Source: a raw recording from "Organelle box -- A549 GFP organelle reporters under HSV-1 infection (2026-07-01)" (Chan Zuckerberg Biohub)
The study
Live human A549 lung adenocarcinoma cells, each well carrying one GFP-tagged marker (NPM1, H2BC21, SLC3A2, ACTB, G3BP1 or CLTA), are left uninfected or given mCherry-tagged herpes simplex virus 1 (HSV-1) at MOI 3 and imaged on a spinning-disk confocal.

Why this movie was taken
It is one of 16 infected fields from well B4 with the ACTB marker; 9 uninfected control fields come from well A4. It was not chosen for what it shows. Four panels show the same field: top left, GFP-ACTB (actin cytoskeleton), a maximum projection that may not span the cells' whole depth; top right, label-free phase, one plane; bottom left, the virus's mCherry, which fills infected cells, one plane; bottom right, Hoechst (DNA), one plane. There are 7 frames, at 0, 3, 6, 9, 12, 15 and 18 h after virus was added; 0.351 µm per pixel. Cells can move, divide or detach unseen between frames. Fluorescence is shown with gamma 0.7 and fixed contrast, and the brightest parts can saturate. Bleaching, drift and focus are not corrected. Fields of one well may overlap and are not independent replicates.

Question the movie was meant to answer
What, if anything, changes in GFP-actin, cell shape, viral mCherry and nuclei over 18 h after HSV-1 is added, compared with uninfected cells?

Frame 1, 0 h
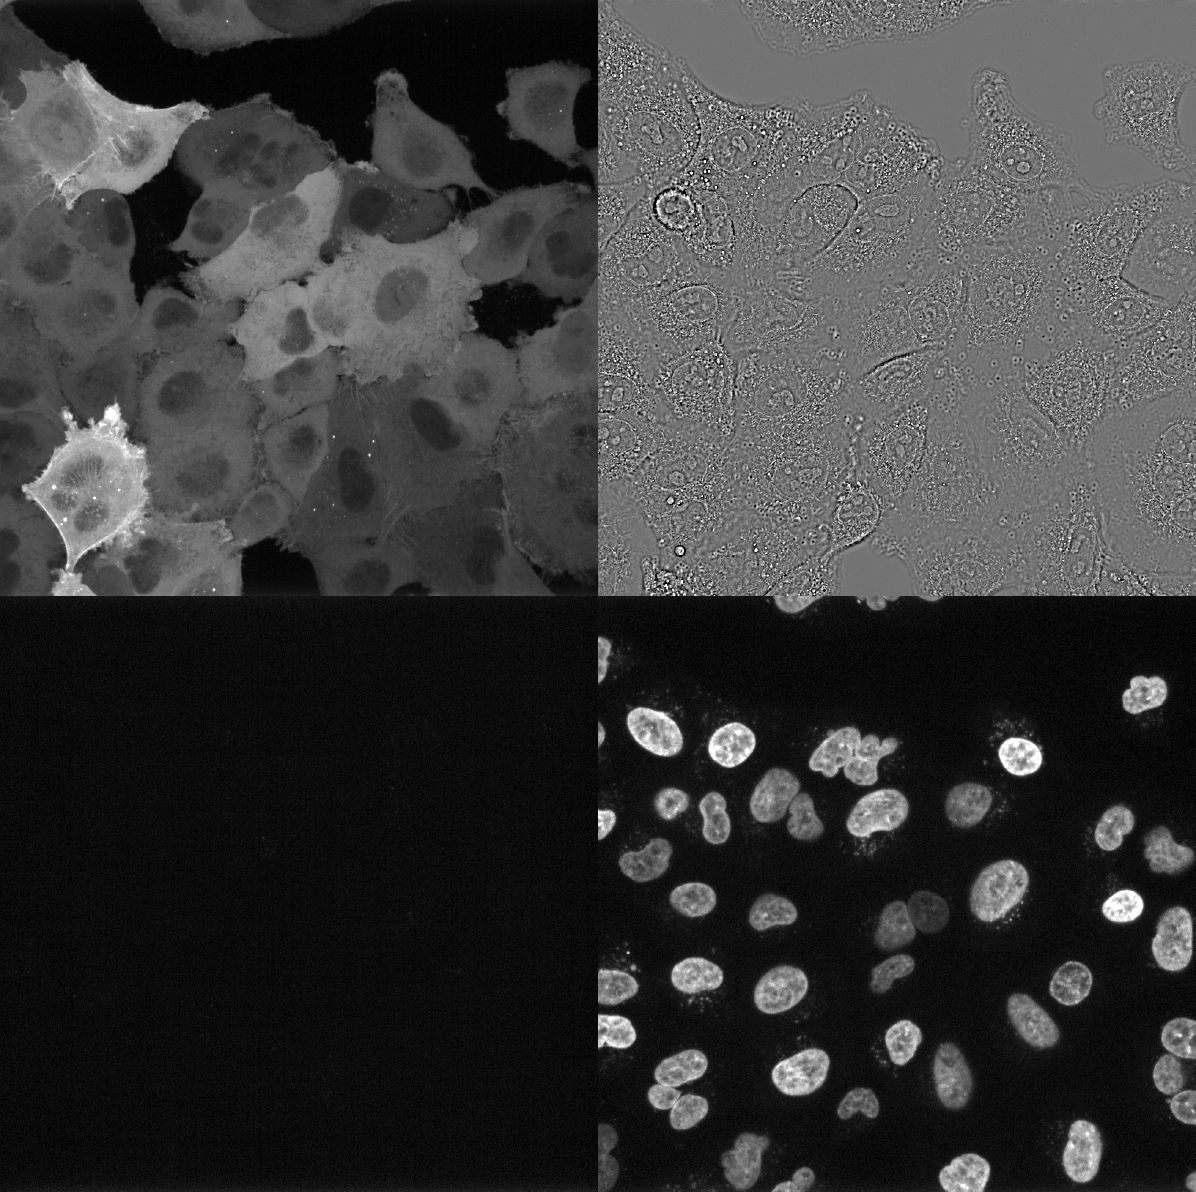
These A549 cells are a spread epithelial sheet at baseline, before HSV-1 has had time to express its genes. They adhere through actin that constantly polymerises and disassembles: cortical networks set cell shape, ruffles and spikes probe free edges, and contractile bundles pull on adhesions. GFP-ACTB reports both filaments and the soluble monomer pool, so the diffuse cytoplasmic signal, weaker over nuclei, is probably largely monomer or fine meshwork. A few cells carry far more GFP-ACTB than their neighbours and show fibres and a ruffled or spiky margin; this probably reflects uneven expression of the tag, so each cell is best compared with itself.

In other work, HSV-1 fuses with the cell, its capsid travels along microtubules to a nuclear pore, and viral DNA enters the nucleus, where replication compartments displace host chromatin. The experiment asks how that programme alters actin, adhesion and nuclei.

No cell shows mCherry above background, as expected before viral gene expression; this does not show whether virions have bound. Cells are flat with granular cytoplasm and visible nucleoli, and Hoechst shows textured interphase chromatin. Several nuclei are already lobed or clustered, and one cell is rounded, so such features cannot later be credited to infection alone.

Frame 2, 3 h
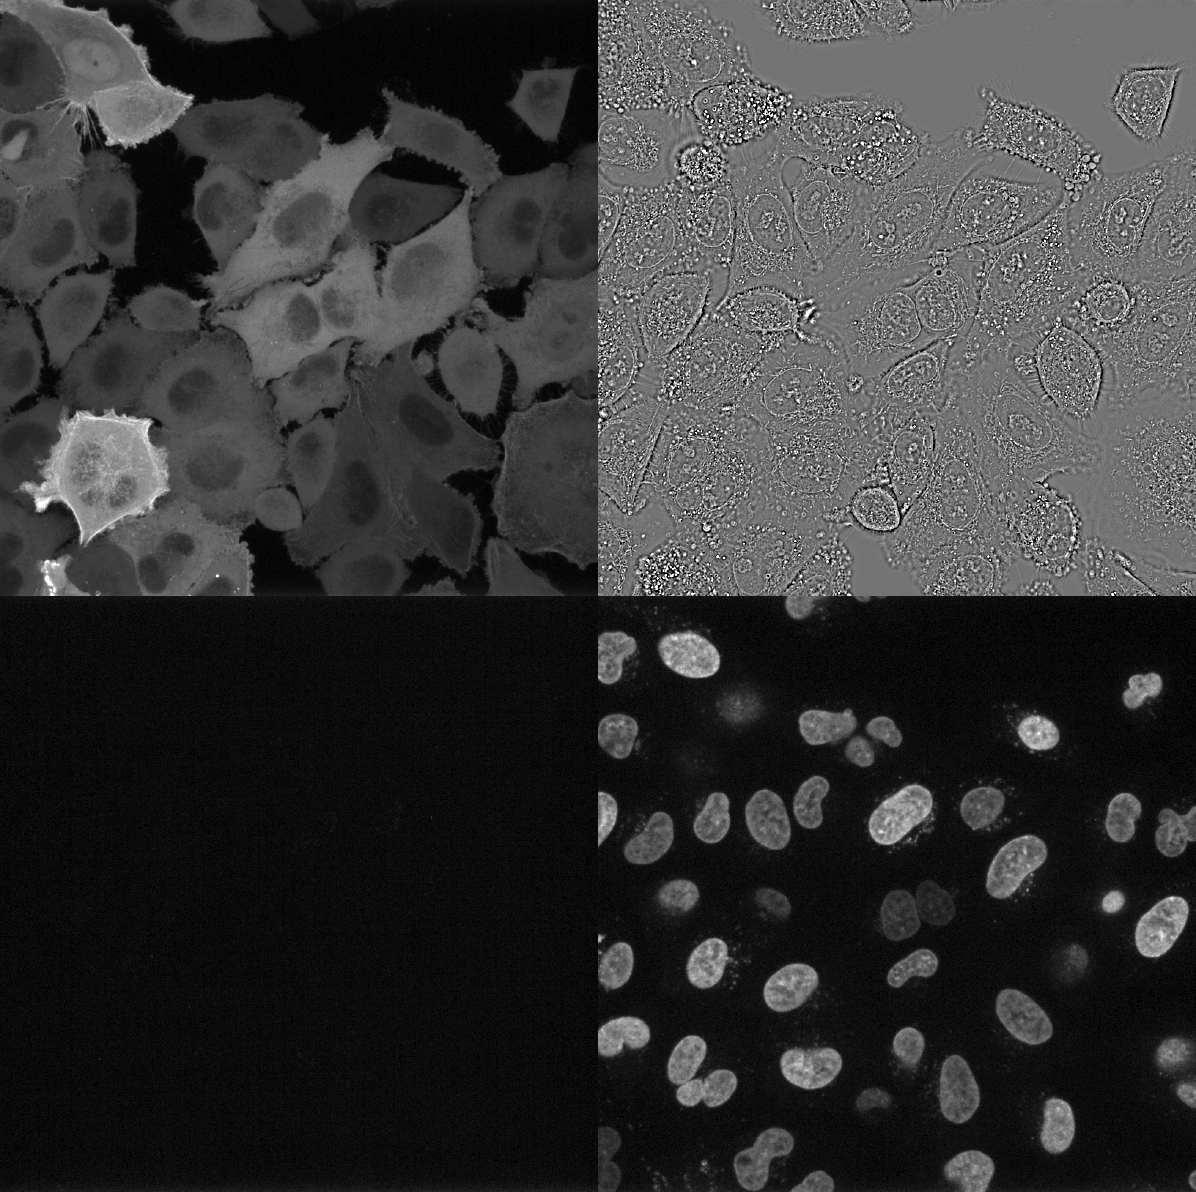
Many cells have begun to draw in their edges over these three hours, probably because tension now exceeds adhesion at parts of their margins. Gaps have opened between neighbours; the strongly labelled cell with the broad ruffled lamella at mid-field has narrowed to a tapered shape, and many borders carry fine spikes, probably retraction fibres still attached to the substrate. Several cells look taller, with stronger phase edges, and a few nuclei are blurred and dim, as expected if they rose out of the single Hoechst plane. The response is uneven and the net loss of spread area is still small, from about 82 to 80% of the field: a large cell at the right margin remains broadly spread.

Actomyosin contraction or weakened adhesion could explain this. Uninfected fields do the opposite over the same hours, gaining 3-13 points of cover as cells keep spreading, so imaging alone does not cause it. HSV-1 entry signalling or proteins delivered with the virions are possible triggers; so is something else in the inoculum, since no mock-inoculated well is described.

mCherry remains at background, so reporter expression is undetectable, though entry and early viral transcription could already be under way. Nuclei show no clear chromatin displacement; Hoechst also dims in uninfected nuclei, so part of its general fall comes from dye or bleaching.

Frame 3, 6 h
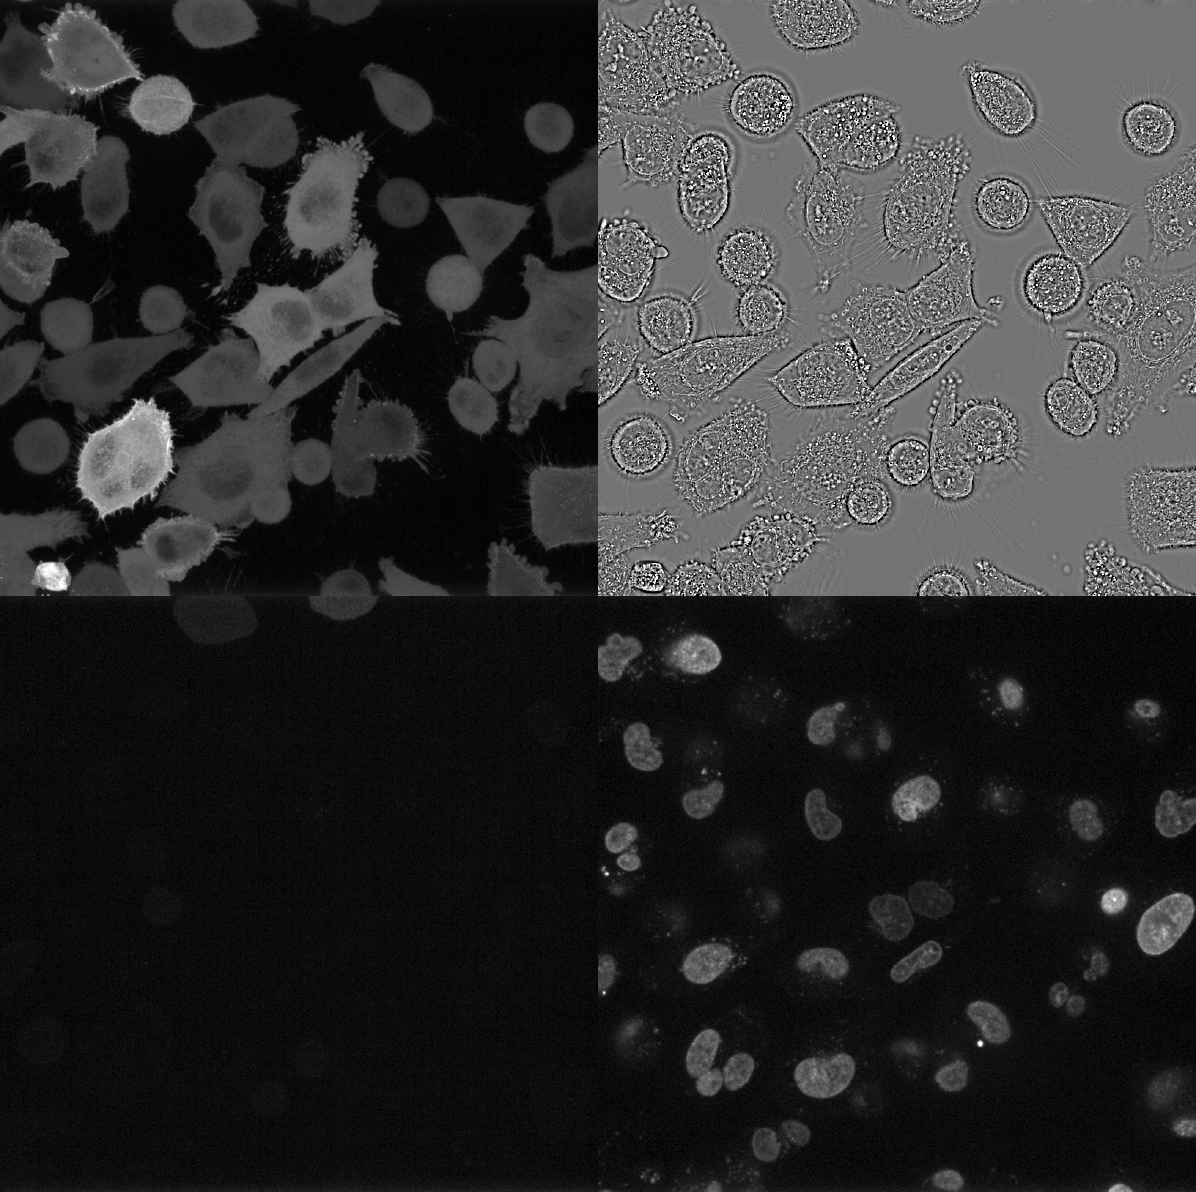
The sheet has broken into separate cells as retraction spreads: many cells have rounded into smooth spheres, while others are spindle-shaped or blebbing, and cell cover has dropped from about 80 to 52% of the field. Even the broad cell at the right margin has drawn in. Dotted GFP-ACTB trails and fine fibres beside shrunken cells suggest that adhesion remnants and retraction fibres stayed on the substrate, supporting the earlier reading. Probably adhesions are being released while cortical actomyosin still pulls; actin itself is not obviously lost, and the strongly labelled multilobed cell keeps its bright, spiky cortex.

The first faint mCherry appears, mainly in several rounded or smooth-edged cells, so viral expression is starting unevenly. The brightest GFP-ACTB cells lack it, arguing against bleed-through, although thick round cells put more cytoplasm in the single plane. Uninfected fields continue to close their gaps, with round cells only occasional, so the collapse belongs to the virus-treated well. Because it precedes detectable reporter, it probably reflects entry or early viral functions. In infected fibroblasts the incoming host-shutoff nuclease vhs lowers integrin and focal-adhesion transcripts (PMC7925104), one possible route to weaker adhesion here.

Rounded cells' nuclei are mostly blurred, consistent with rising out of focus; this hides chromatin changes and leaves mitosis possible in individual cells.

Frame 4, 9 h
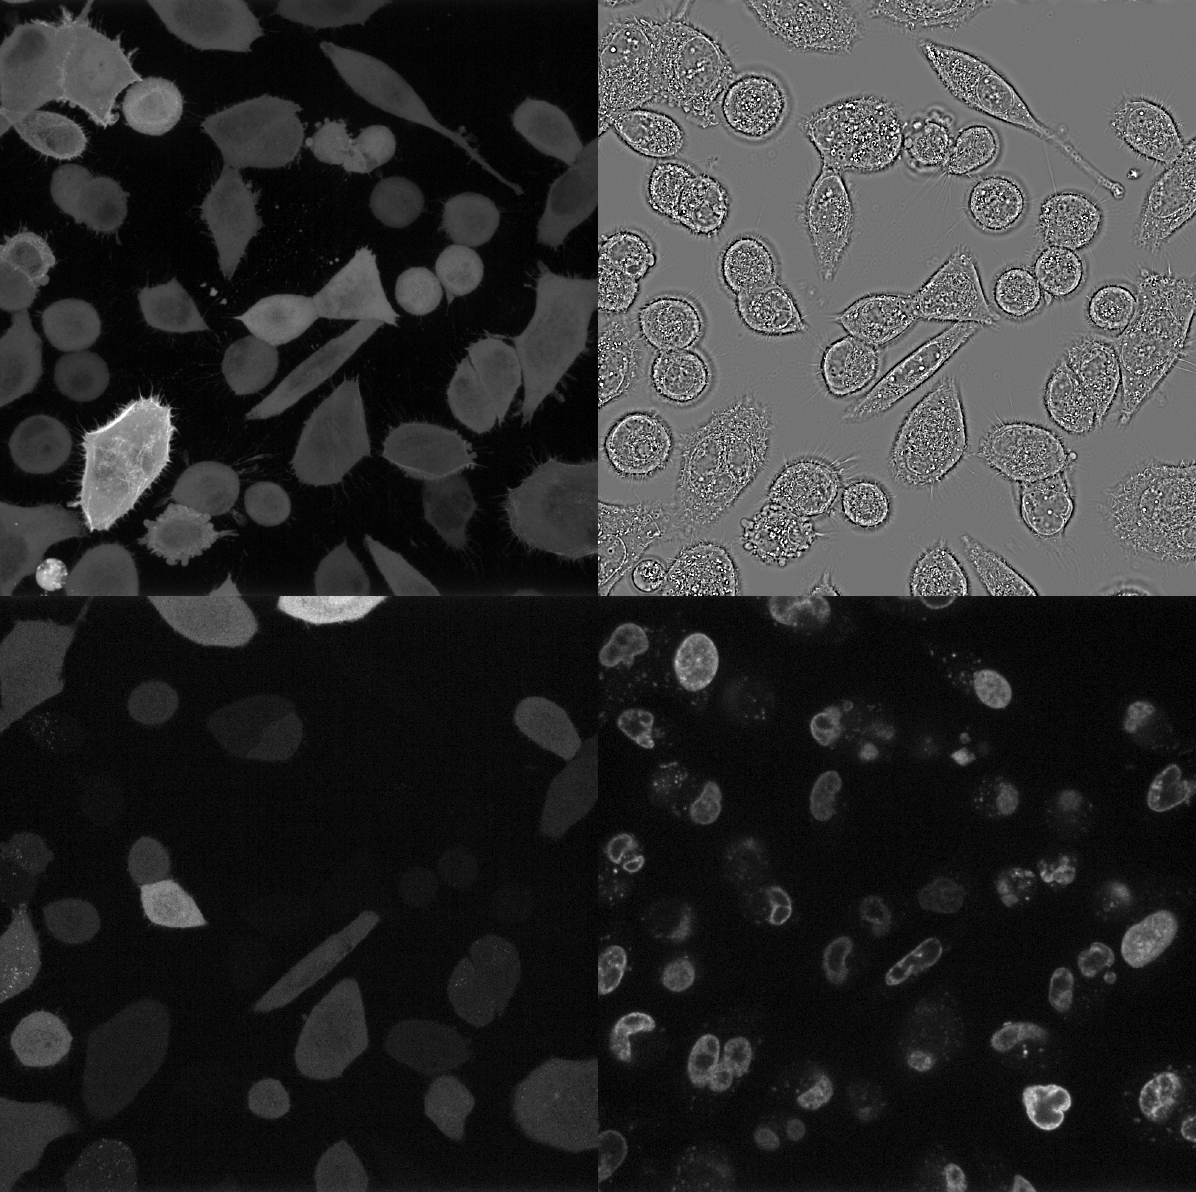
Viral gene expression is now established in much of the population, and nuclei are being reorganised, probably by growing HSV-1 replication compartments. mCherry has risen from barely detectable to clear but very unequal levels. Over the same three hours, many nuclei have changed from textured to a bright Hoechst rim or clumps around dark interiors, the chromatin displacement expected from other work. The small, strongly mCherry-positive polygonal cell and the mCherry-positive spindle cell both show it. The broad right-margin cell and the new long-tailed cell lack clear mCherry and keep evenly textured nuclei. The match is imperfect: some reporter-poor cells also have hollow or clumped nuclei, so reporter may lag.

Shape follows infection less closely: mCherry-positive cells may be round, tapered or polygonal, and the reporter-negative right-margin cell has narrowed further. Actin persists; the strongly labelled multilobed cell, now weakly mCherry-positive, has elongated and keeps fibres and a spiky cortex. Nuclear shadows in GFP-ACTB have faded in several cells, perhaps because thicker cytoplasm overlies them.

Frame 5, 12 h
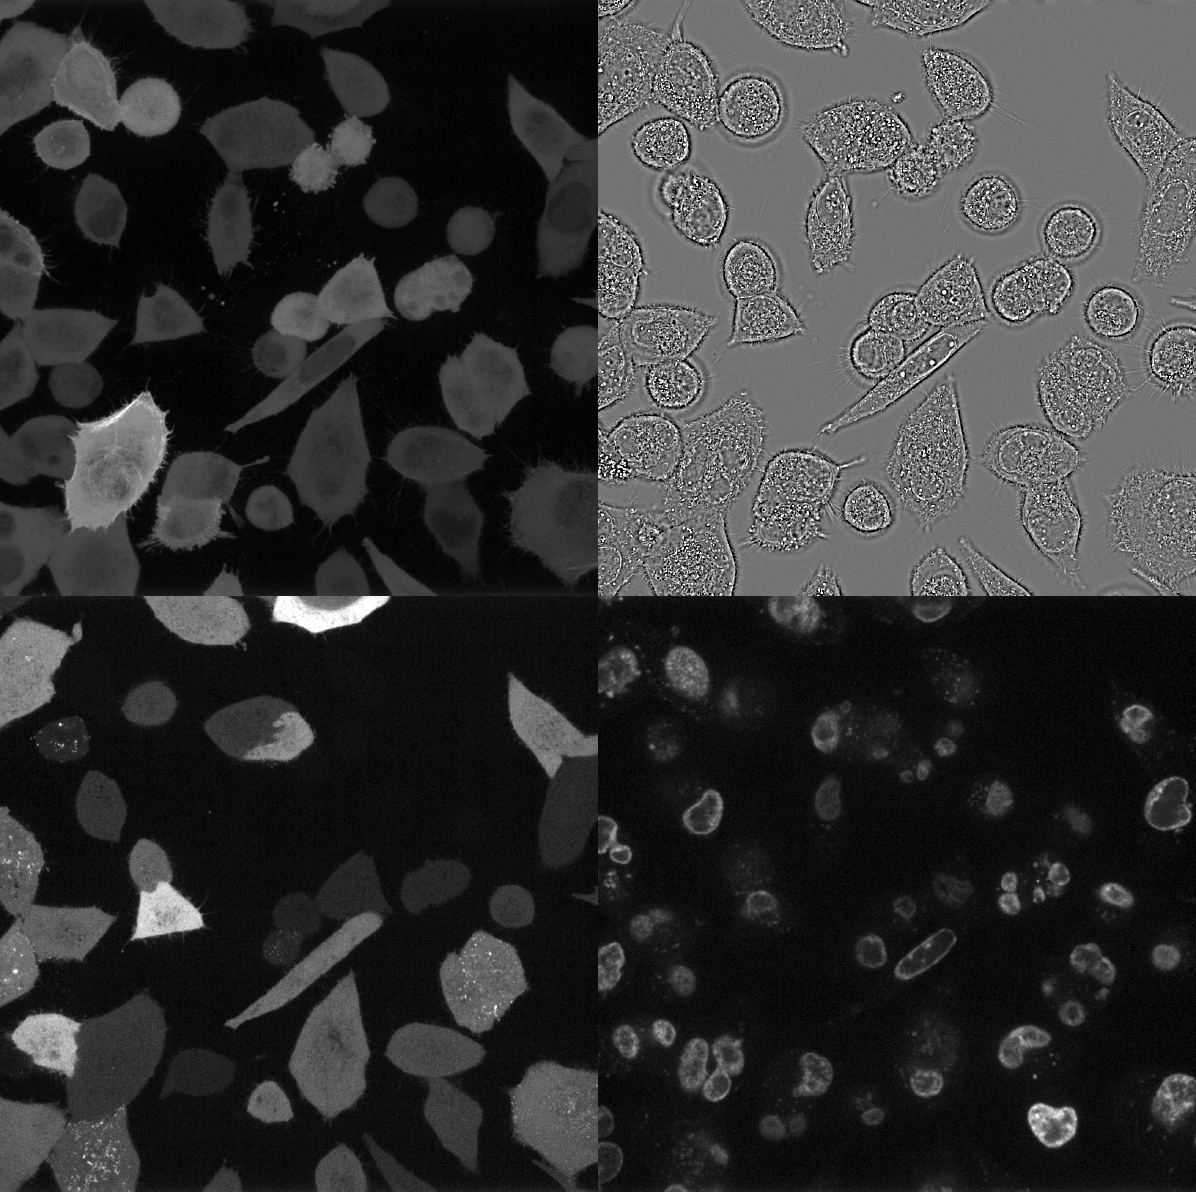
Infected cells keep synthesising viral reporter, but rounding is not a one-way collapse. mCherry has climbed in most positive cells, while several that were round at 9 h have flattened into polygons, including the bright one beside the strongly labelled GFP-ACTB cell. Those cells can still build adhesions, and that strongly labelled cell keeps the dense actin bundle it already had along one edge at 9 h. Conversely, a reporter-negative cell at the upper left with a still-textured nucleus has retracted into a spiky lens, and the long-tailed cell has withdrawn its tail. Retraction therefore does not require detectable reporter.

Two tightly apposed cells share an interdigitating border, with mCherry far higher on one side, so their cytoplasms have not mixed. Two other pairs look joined. Two round cells with matching GFP-ACTB and mCherry, which at 9 h had replaced what looked like one round cell, now form one multinucleate body with even mCherry. Near the right margin, two halves split by a cleft at 9 h have also become one multinucleate polygon. Failed division of sister cells or cell fusion could each produce this.

Some further nuclei have hollow, rimmed Hoechst, including some in weakly mCherry-positive cells, supporting reporter lag. mCherry puncta have brightened in some cells, perhaps aggregated or lysosomal reporter. Two reporter-negative cells are covered in blebs, from cortical contraction or early death.

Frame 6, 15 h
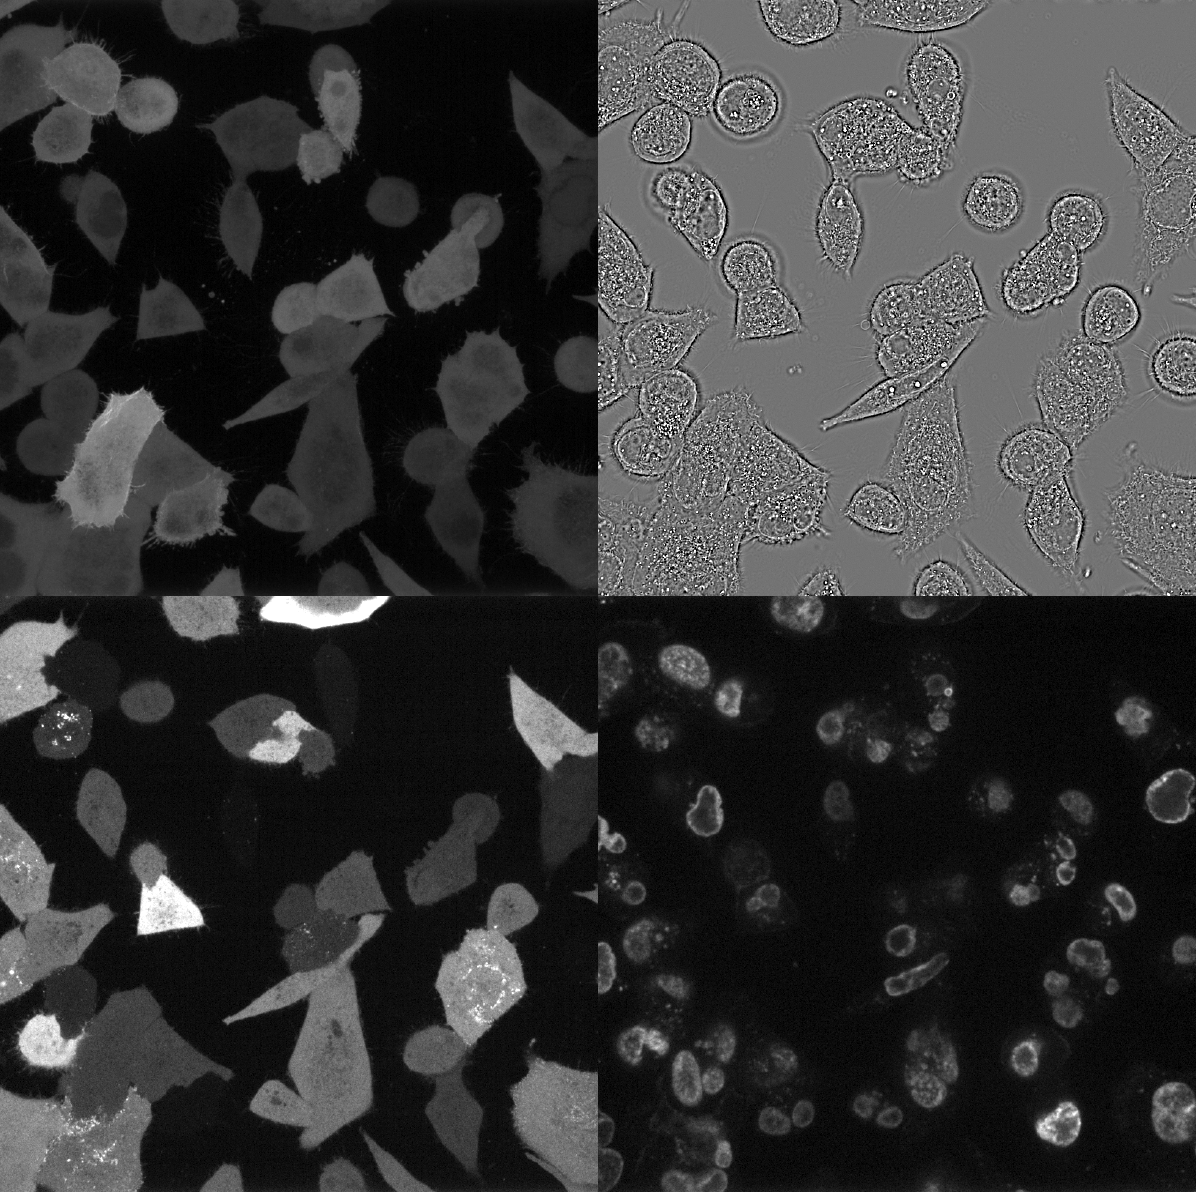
Viral expression is reaching the slower cells while infected cells keep remodelling their adhesions. mCherry is now faint in the upper-left cell that had retracted, though its nucleus is still textured. Both blebbing cells have survived: one has elongated, and the other has gained mCherry. A round cell above mid-field remains reporter-negative, so rounding still does not track reporter.

Several positive cells have flattened, including the merged pair, now a ragged polygon with a finger over its round neighbour; others, such as the oval cell at lower right, have rounded. These moves nearly cancel: cell cover stays near 47%. The strongly labelled GFP-ACTB cell has narrowed, and its dense edge bundle has given way to short bundles near one end. Sharp mCherry or GFP-ACTB borders persist between most touching cells, arguing against widespread fusion. The merged pair keeps one outline and even mCherry, so its joining looks lasting.

In the multinucleate polygon near the right margin, mCherry puncta now ring a Hoechst-poor centre with the nuclei arranged around it. Vesicles or aggregates have probably been carried along microtubules toward a shared centrosomal or Golgi region. The large upper-right nucleus has a cleaner Hoechst rim and emptier interior, consistent with continued chromatin displacement.

